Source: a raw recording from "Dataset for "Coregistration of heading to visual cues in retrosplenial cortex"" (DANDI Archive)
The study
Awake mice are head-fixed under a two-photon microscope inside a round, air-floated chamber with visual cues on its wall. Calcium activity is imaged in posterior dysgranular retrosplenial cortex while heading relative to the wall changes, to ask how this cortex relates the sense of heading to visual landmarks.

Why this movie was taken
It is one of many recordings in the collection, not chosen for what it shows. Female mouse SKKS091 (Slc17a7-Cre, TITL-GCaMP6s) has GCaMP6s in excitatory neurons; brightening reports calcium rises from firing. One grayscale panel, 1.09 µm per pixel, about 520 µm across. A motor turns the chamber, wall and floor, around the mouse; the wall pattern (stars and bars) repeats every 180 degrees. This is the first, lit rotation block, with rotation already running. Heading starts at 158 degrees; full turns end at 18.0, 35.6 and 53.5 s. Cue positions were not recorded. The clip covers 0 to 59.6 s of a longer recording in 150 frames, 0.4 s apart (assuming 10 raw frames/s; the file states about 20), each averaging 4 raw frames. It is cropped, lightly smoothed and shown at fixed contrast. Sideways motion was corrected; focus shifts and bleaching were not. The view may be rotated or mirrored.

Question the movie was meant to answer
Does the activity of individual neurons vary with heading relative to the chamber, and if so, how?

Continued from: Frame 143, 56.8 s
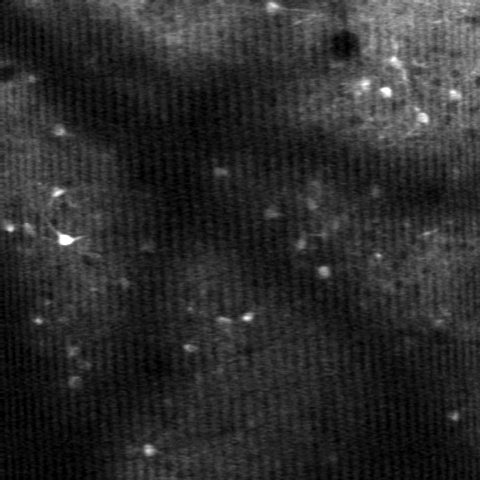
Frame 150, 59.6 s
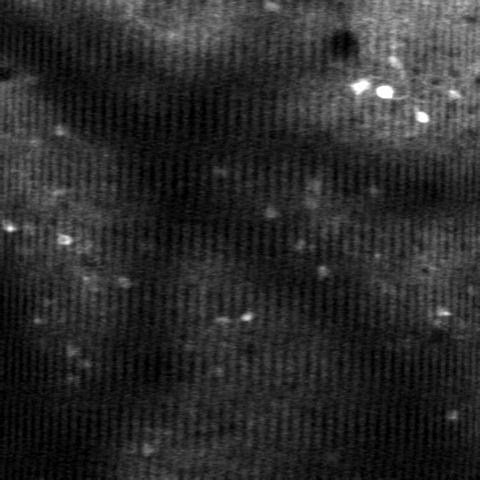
Up to three excitatory neurons in the long-saturated pair's patch probably fired during these 57 degrees or so of rotation. The neuron with short processes brightens from 58.4 s, when sharper processes suggest a focus gain. The compact neuron, already raised since 54.4 s, and its lower partner then climb from 59.2 s, and both saturate by 59.6 s as the dendrite-like process and outer soma dim. A thin process beside the compact neuron lights up too. Firing fits best, but a depth shift could favour all three.

The compact neuron's rise falls about one full turn after 41.2 s. With no comparable rise near 50 s, this favours a single heading over the wall pattern, although its 34.4 and 54.4 s rises fit neither.

The left-hand neuron leaves saturation and shows its ring again by 59.6 s, about 3 s after saturating, so calcium is probably clearing sooner than after 12.0 s. Nearby and lower-edge somata fade too, so drift may contribute. Overall, activity varies strongly, but reliable heading tuning remains unproven here.

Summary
Retrosplenial excitatory neurons can combine landmark vision with head-direction input; GCaMP6s reports their spiking as calcium rises that outlast it. Here the chamber turned about every 18 s while the head stayed still, and a sparse, changing set of cells appeared active. In the brightest neuropil, a compact neuron stayed saturated from 0 s to about 27 s, and its lower partner nearly so; both faded by 30.8 s. The compact one rose partly at 34.0 to 35.2 s, was saturated from 41.2 to 46 s, faded by 49.6 s, rose at 54.4 s and saturated strongly again at 59.6 s with its partner. A neighbour with short processes saturated separately at 33.6 s. A left-hand neuron rose modestly at 3.2 to 3.6 s, flared at 12.0 s, stayed clipped for 12 s and was nearly lost by 34.4 s. The same cell fired again at 55.2 to 56.8 s. Depth shifts repeatedly sharpened unrelated processes together (for example 1.6, 11.6, 20.8, 37.2, 54.8 s), so many apparent onsets and fades cannot be assigned to firing.

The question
Partly. Individual neurons clearly vary in activity while heading changes, but this clip does not establish how, or whether, heading drives them. The compact neuron was saturated at similar headings at 23.2, 41.2 to 44.0 and 59.6 s, and dim at similar headings at 30.8 and 49.6 s, with no rise near 50 s, which favours one heading over the repeating wall pattern. Against it, the cell stayed clipped throughout the first turn and rose at 34.4 and 54.4 s. In another recording of the same field it rose one turn apart, but near heading 330 rather than 270 degrees, and flared once in between. A ring-shaped neuron near the middle peaked at 2.0, 11.6, 30.8 and 50.0 s, roughly half-turn multiples, but was barely visible at 20.8 s and absent near 39 s; its peaks also drifted in heading from turn to turn. In rats, some dysgranular cells do fire in two opposite directions in symmetric spaces (PMC6055052), so such a response is plausible but unproven here. Three turns, clipping and drift prevent a firm answer.

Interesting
1. The compact neuron and its lower partner waned together by 30.8 s and were both saturated at 59.6 s, but only the compact one was at 44.0 s. They may share some input. Low confidence; test with pairwise correlations in multi-plane imaging, in light and darkness.

2. Both strong bursts of the left-hand neuron began within about half a second of the two largest field-wide brightenings (11.6 and 54.8 s), yet it stayed clipped for 12 s the first time and under 3 s the second. Its firing may follow movement or arousal rather than heading alone. Moderate confidence in the timing, low in its cause, because focus changed too. Test with pupil and locomotion tracking, or targeted recording of spikes.

3. Several focus changes came 9 to 10 s apart (1.6, 11.6, 20.8, 30.8, 39.2, 50.4 s), close to half a turn, although others did not. The mouse may brace or step as the floor turns, moving the brain. Moderate confidence in the motion, low in the link to heading. Test with a calcium-independent red label, depth tracking and body video.

